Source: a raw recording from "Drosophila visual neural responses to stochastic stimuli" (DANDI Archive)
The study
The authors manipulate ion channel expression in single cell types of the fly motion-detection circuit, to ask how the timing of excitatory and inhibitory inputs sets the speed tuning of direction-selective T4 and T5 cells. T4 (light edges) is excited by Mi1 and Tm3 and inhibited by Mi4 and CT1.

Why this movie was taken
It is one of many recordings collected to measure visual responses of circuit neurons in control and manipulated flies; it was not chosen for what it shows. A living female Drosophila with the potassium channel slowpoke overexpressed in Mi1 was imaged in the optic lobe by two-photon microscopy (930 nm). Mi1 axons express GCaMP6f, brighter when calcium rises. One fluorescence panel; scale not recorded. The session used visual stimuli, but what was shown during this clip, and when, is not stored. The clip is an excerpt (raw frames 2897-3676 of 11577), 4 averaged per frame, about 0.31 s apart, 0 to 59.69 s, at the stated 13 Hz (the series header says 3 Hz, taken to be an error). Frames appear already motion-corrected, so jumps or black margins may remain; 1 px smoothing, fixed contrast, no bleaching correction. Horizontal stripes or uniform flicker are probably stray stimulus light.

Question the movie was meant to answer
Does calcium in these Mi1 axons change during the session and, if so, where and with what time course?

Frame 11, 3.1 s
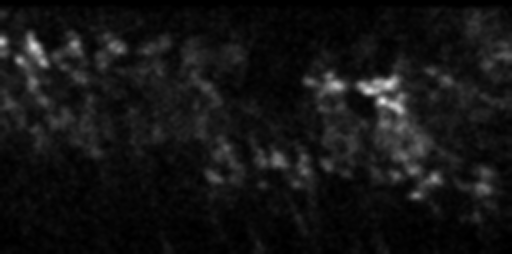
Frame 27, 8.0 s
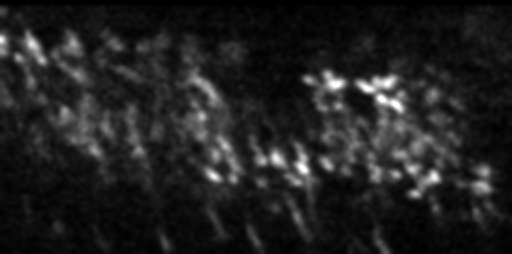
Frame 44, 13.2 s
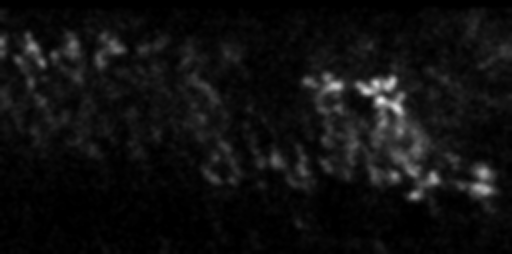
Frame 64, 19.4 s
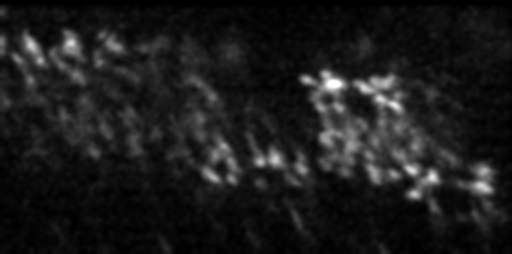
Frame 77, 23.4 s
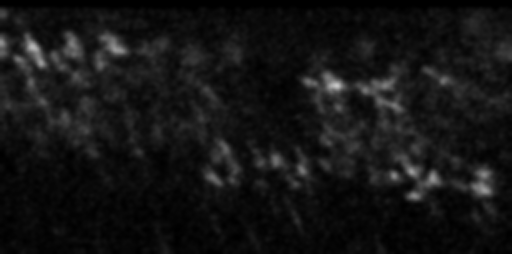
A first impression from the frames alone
Phase order follows position and closes on itself, like one slow band crossing the columns with a repeat inside the field. Seen: the distant terminal nearest the array centre and the oblique neurite share a phase, although they lie on opposite sides of the array. Columns between them peak in spatial order: mid-array arbors and lower-tier swellings first, then the bright group. The switch of the neurite's set off and the group on repeats near 7.5, 17.7, 27.9, 38.0, 48.2 and 57.7 s. Established: Mi1 is columnar and retinotopic, so order along the array maps to order in visual space. Inference: a wide-barred pattern drifting at about 0.1 Hz would give the order, the spatial repeat, the near 50% duty and the sharp switches. A two-place alternation would give only two phases. The sequence could therefore recover the lost stimulus, including its direction and bar width in columns.

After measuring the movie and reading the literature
Fly visual axons alternate; no slow travelling band
In one fly, groups of visual axons brighten and dim in opposition about every 10 seconds, and most areas with a clear switch change at nearly the same moment, so the apparent slow travelling order mostly reflects differently shaped responses and not a band sweeping across the columns.

What could not be tested comes first: the stimulus log, the full recording and 13 Hz timing are unavailable, and the source paper could not be opened. The cause is therefore inferred. The result below is for one fly and one minute.

Mi1 neurons are columnar, so position in the medulla maps to position in visual space (established). The first reader saw phase ordered by position and inferred a wide bar drifting slowly across the columns.

The rhythm and order are real. Power peaks at 0.1 Hz. Fitted peaks run from about 5 s at upper left through 9.2 to 9.6 s in mid arbors and swellings to 0.2 to 0.7 s in the bright group, then return to 5 s in the oblique neurite. That last return is a jump with few phases between.

A drifting bar must switch columns at successive times. At the switch near 7.5 s and its repeats, 221 of 227 tiles with a clear step, out of 293 rhythmic tiles, step within 0.4 s of one time. Of the 102 whose phase predicted a step more than 0.6 s away, all 102 do so; simulated drift gives 8 of 99. What differs is sign and shape: bright group and neurite sustain in opposition, mid arbors jump and decay, the left ramps. Sinusoids fitted to such shapes give intermediate phases.

Some measurements go the other way. With no reference, only 24 of 65 such tiles are simultaneous (simulated drift 3 of 67). At the second switch the counts are 20 of 41, or 3 of 42 without a reference. Observed times retain a slope of 0.22 to 0.62 on predicted times. A two-state model without transients predicts held-out mid-array cycles worse than drift; with transients it wins or ties in six of eight regions. An ordered lag from -0.3 to +0.1 s remains, about one 0.31 s frame.

Could processing have produced it? Averaging four raw frames cannot make a 10 s alternation but hides order below about 0.3 s; the excerpt limits us to about six cycles; single-plane imaging could turn movement into brightness change. The field does shift vertically by about 1.3 px between states, but aligned structures match (r 0.96 to 1.00; 0.83 at the neurite) and brightness still differs, 1.87-fold in the bright group and 0.59-fold in the neurite. Reference division can imprint edges, hence the unreferenced counts.

A period near 10 s appears in 5 of 5 other movies, weakly in one, controls included, so slowpoke need not be its cause. Simultaneous switching was tried in one, with mixed results. The nearest opened paper, PMC6823504, images Mi1 under stochastic full-field stimuli without this alternation. Recovery of stimulus direction and bar width is not supported.

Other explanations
1. Slow drifting wide bar, about 8%. For: ordered, half-stable phase; graded phase in control 15983279; nonzero slopes, especially without a reference (0.47, 0.62). Against: 102 of 102 vs simulated 8 of 99, and 24 of 65 vs 3 of 67 with no reference; gap in phases. Edge share does not separate the models for in-between-phase tiles (0.51 vs 0.52), nor at x<60 (0.49 vs 0.48), but does at x60-158 (0.44 vs 0.32) and x>=158 (0.54 vs 0.37).
2. Fast sweep or border crossing at the switch in about 0.4 s, about 7%. For: ordered residue -0.3 to +0.1 s from x60 to x256. Against: only about one 0.31 s frame; waveform or latency would do the same.
3. Stimulus-locked movement or focus change, about 7%. For: 0.1 Hz vertical shift, R2 0.56; neurite texture r 0.83. Against: same texture elsewhere after alignment, opposite brightness changes persist. The shift may be a registration bias: r 0.75 with bright/neurite balance overall, but only -0.02 and 0.36 within states.
4. Repeated noise of about 10 s, about 3%: high-passed common signal correlates only 0.24 at lag 30 and about 0.1 at lags 32-33.

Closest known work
Nearest opened: PMC6823504. Same: two-photon imaging of Drosophila Mi1 at about 13 Hz under a 10 min stochastic visual stimulus. Differs: dendrites, ArcLight and iGluSnFR, full-field binary noise; no 10 s alternation or phase by position in the passages read. Left as new: only a description of place-dependent opposite-sign 10 s responses in Mi1 axons to an unknown stimulus.
PMC8371135 (passages opened): calcium receptive fields of Tm9 and T5 with bars, noise and gratings. Same: place-dependent columnar responses. Differs: cell type, known stimuli.
PMC3466426 (not opened; abstract): calcium imaging of blowfly medulla ensembles under spatial and temporal brightness modulation.
None of the searches that ran described this alternation.

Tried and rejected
Division by mean or ROI median kept the phase order but can imprint edges; a local reference and no reference were added. Edge share was indecisive for in-between phases. The first registration underestimated vertical shift (0.40 vs 0.85 px amplitude). Position-binned edges without a reference were dominated by common flicker. Plot failure and script failure were rerun. Switch times for 15983279 were set by hand, so its counts are tentative. Could not be run: stimulus comparison, phase over all 11577 raw frames, finer timing at 13 Hz.

